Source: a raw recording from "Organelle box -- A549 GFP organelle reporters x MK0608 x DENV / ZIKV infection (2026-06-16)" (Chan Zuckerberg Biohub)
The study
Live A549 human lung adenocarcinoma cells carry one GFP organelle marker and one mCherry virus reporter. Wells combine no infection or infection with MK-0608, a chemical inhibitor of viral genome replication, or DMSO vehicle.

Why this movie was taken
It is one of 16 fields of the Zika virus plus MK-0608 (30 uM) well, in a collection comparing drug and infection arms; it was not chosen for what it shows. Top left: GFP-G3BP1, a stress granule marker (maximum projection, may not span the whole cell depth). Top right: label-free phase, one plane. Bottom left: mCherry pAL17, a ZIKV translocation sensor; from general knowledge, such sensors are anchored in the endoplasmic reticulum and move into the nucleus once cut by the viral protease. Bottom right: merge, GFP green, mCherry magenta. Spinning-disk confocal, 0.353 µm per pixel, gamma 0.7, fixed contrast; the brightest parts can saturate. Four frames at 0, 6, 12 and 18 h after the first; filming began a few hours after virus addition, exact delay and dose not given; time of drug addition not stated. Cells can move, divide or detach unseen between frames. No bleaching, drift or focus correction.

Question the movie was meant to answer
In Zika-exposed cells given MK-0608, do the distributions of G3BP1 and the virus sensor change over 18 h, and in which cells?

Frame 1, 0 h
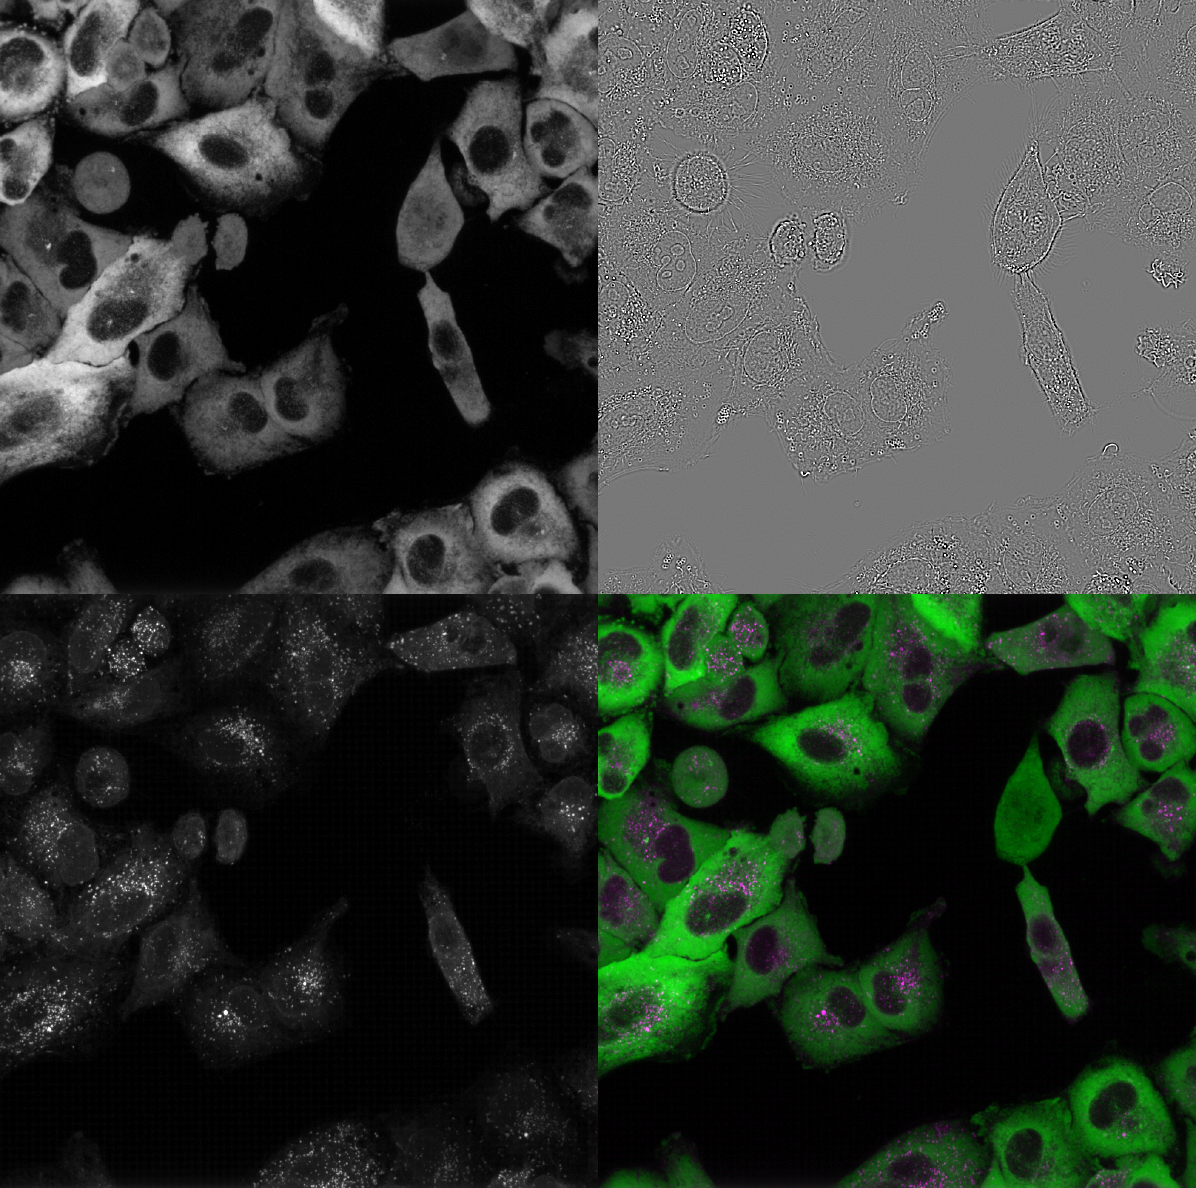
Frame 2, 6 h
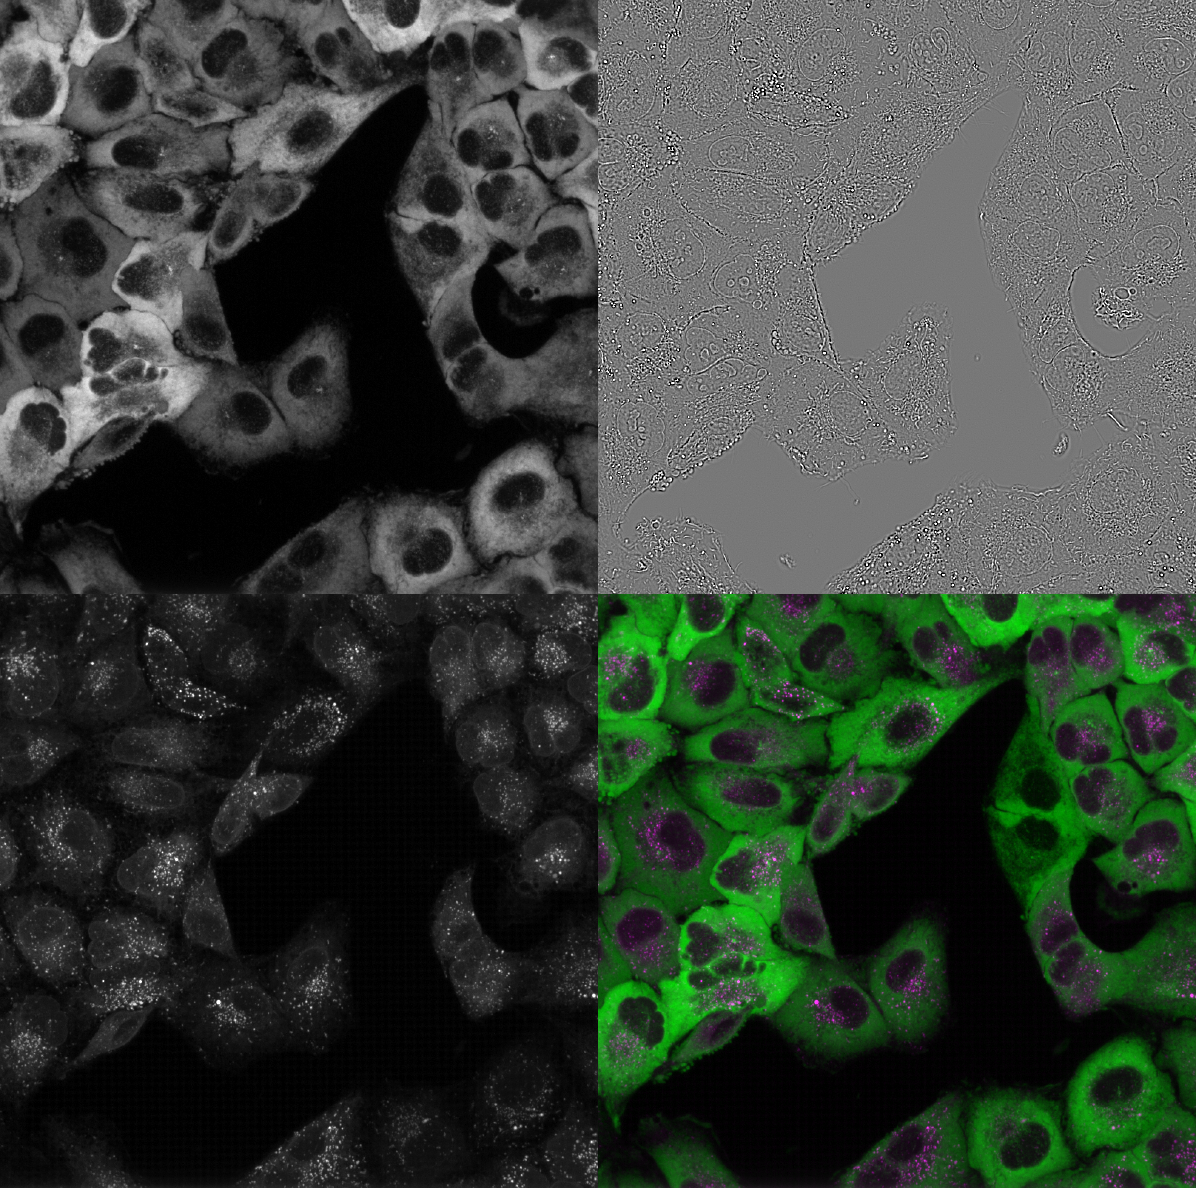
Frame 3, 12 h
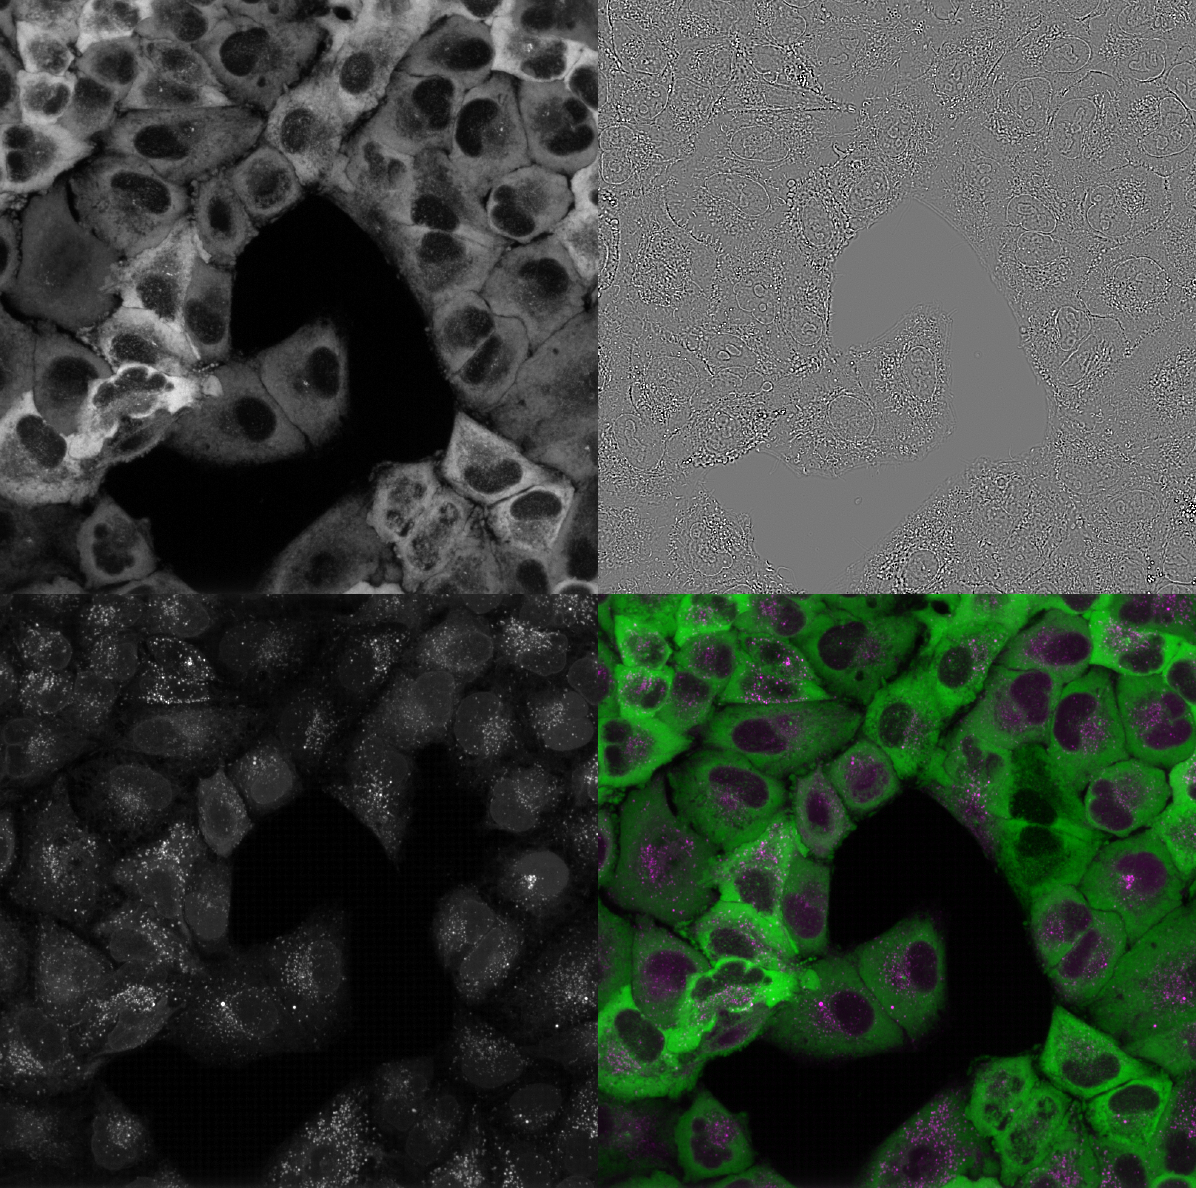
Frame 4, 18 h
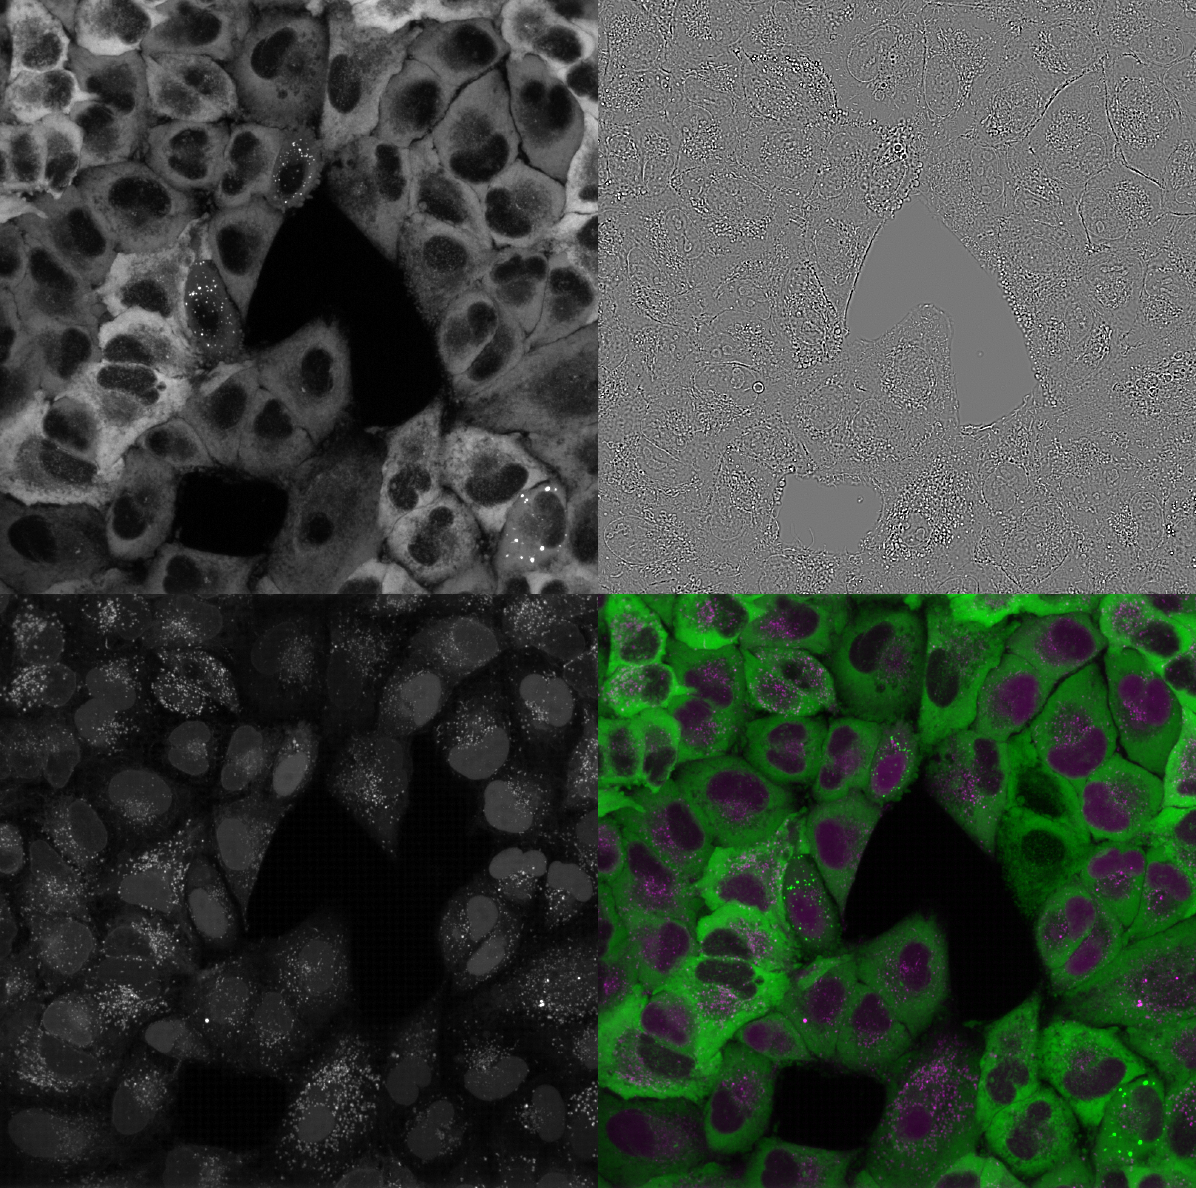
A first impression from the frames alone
Stress granules appear in only three cells, each with nuclear-enriched sensor. Seen: G3BP1 is smooth in the matching cells at 12 h and forms bright foci in three cells at 18 h; the notes find nuclear enrichment of sensor in all three. No granules are evident in cells with dark nuclei. Inference: protease activity may be a precondition for granules but not sufficient. Viral load above a threshold, PKR level, or a cycle of granule assembly and disassembly caught by chance in a 6 h sample could decide which cells show them. Three cells cannot separate these.

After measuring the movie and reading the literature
Virus-sensor rise accompanies, but does not predict, granules
In four fields of Zika-exposed lung cells given a replication blocker, 14 of 172 measured cells had bright G3BP1 granules at the last time point; they tended to have more virus sensor in the nucleus, but 4 of the 14 were within the uninfected range and most high-sensor cells had no granules.

Tests this claim needs but cannot get here: dsRNA, phospho-PKR, phospho-eIF2alpha and RNase L readouts, replicate wells, and sampling faster than 6 h. The tests that could be run came out mixed.

Three cells in this Zika + MK-0608 field do have bright compact G3BP1 foci at 18 h, and a label-free cluster search finds 0, 0, 0, 3 across the frames. Only two of the three have strongly nuclear sensor, ranked 1 and 6 of 47. The third ranks 30th, within the uninfected range, although it rose on its own track and its nucleus/cytoplasm ratio is raised.

The pattern repeats in 4 of 4 D6 fields, with 14 of 172 measured cells; the uninfected, drugged field has no clusters. One Zika field without drug has many by 12 h. With one well or one field per arm, a drug effect is not established.

In D6, granule cells have more nuclear sensor (AUC 0.74, 0.69-0.79 in each field), robust to leaving out any field. But 3 of 14 are at or below the uninfected 95th percentile and 4 of 14 at or below its maximum. At the control-set cut the contrast is 11/94 against 3/78 (p = 0.09), and the nucleus/cytoplasm ratio gives p = 0.15, or 0.058 one-sided within fields. In the drug-free field at 12 h there is no difference (p = 0.70). So 'precondition' is not shown. 'Not sufficient' is: 83 of 158 granule-free D6 cells exceed the uninfected 95th percentile.

I infer, at about 65%, that progressing infection raises protease and dsRNA together and a dsRNA response condenses G3BP1. Sensor rose before granules in the one matched cell. This is an example, not a rule.

'Stress granule' should be held loosely: wild-type A549 given dsRNA make small round RNase L-dependent G3BP1 bodies. G3BP1 alone cannot separate them.

Could processing produce it? Maximum projection can place cytoplasmic foci over nuclei, hide foci outside the stack or stack overlapping cells, so foci over a nucleus are not called nuclear, and one low-sensor granule cell in other4 overlaps a neighbour. Saturation affects focus brightness, not presence. The same projection and contrast give no clusters in the control, so it does not explain the granules. Six-hour excerpting can hide transient granules. Reduced size limits focus sizing, and sensor values, from display-scaled 8-bit data, are relative.

Nearest opened work: about 10% of Zika-infected Huh7 cells have TIA-1 granules. What remains new is the same-cell sensor comparison under MK-0608, a modest new case of known heterogeneity.

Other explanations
1. RNase L-dependent bodies rather than stress granules, about 50% for at least some cells. SEEN: small round foci in the apex and left-edge cells, fewer and brighter ones in the lower-right cell. PRINT: wild-type A549 given dsRNA make small round G3BP1 bodies requiring RNase L. Against: size at 0.353 um per pixel is not diagnostic, and the lower-right foci are large. Needs RNase L/PKR knockouts or poly(A) and TIA1 staining; cannot be run.
2. Reporter expression, cell thickness or compaction inflating nuclear sensor, about 35% contributor. For: the association weakens to AUC 0.62 with the nucleus/cytoplasm ratio; the apex cell is small. Against: the absolute association holds in each field.
3. Granule cycling caught by chance at 6 h sampling, about 20% contributor. Untested; many C6 cells have granules at both 12 and 18 h, but cells were not tracked for this.
4. Drug or transgene stress without virus, about 7%. Against: 0 clusters in B6_6. For: one field only, and p = 0.08.
5. Imaging artefact, under 3%; see full report.

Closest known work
Nearest opened: PMC6613768 (passages read). Fixed Huh7 at 24 h after Zika: about 10% of infected cells have TIA-1 granules, 1-25% by marker. Same: a minority of infected cells. Different: no drug, live imaging or protease sensor. What is left as new is only the same-cell comparison of granules with a protease sensor under MK-0608.
PMC7008361 (passages read): wild-type A549 given poly(I:C) make small round G3BP1 RNase L-dependent bodies, not canonical stress granules. Same cell line and marker; different trigger.
PMC10830107 (passages read): Zika and West Nile stress granules in RNase L-knockout A549; says wild-type A549 make only RLBs in response to dsRNA. No sensor or drug.
PMC8177694 (passages read): dengue-positive A549 cells with and without RNase L activation in one culture. Same idea of infected non-responders; RNA FISH, not granules against a sensor.
PMC12336820 (passages read): ER-to-nucleus protease reporter; no granule comparison in the passages read. PMC9640912 (abstract opening only): related dengue reporter.
PMC4862633 (abstract opening only): 7-deaza-2'-C-methyladenosine inhibits Zika in vitro; that this is MK-0608 is general knowledge.

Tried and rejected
Automatic nuclear segmentation missed or merged nuclei; hand-placed, unblinded nuclear points were used instead. Whole-field focus counts carry a background of dots (uninfected 29, 25, 15, 21; main 12, 23, 25, 36), so per-cell counts and automatic clusters were used. G3BP1 depletion in granule cells was dropped: cytoplasmic GFP in C6 at 12 h was higher, not lower, in granule cells (212 against 153, p = 0.12; automatic p = 0.08), and fell only 112 to 103 in the left-edge cell. Granule cells at two image edges were not measured by hand. C6 cells were hand-selected.
Disclosure: /data held decoded folders I had not opened. Wrongly assuming D6_10 was 'other10', I measured that folder in a check, exceeding my five openings; those four lines were discarded and support nothing here.

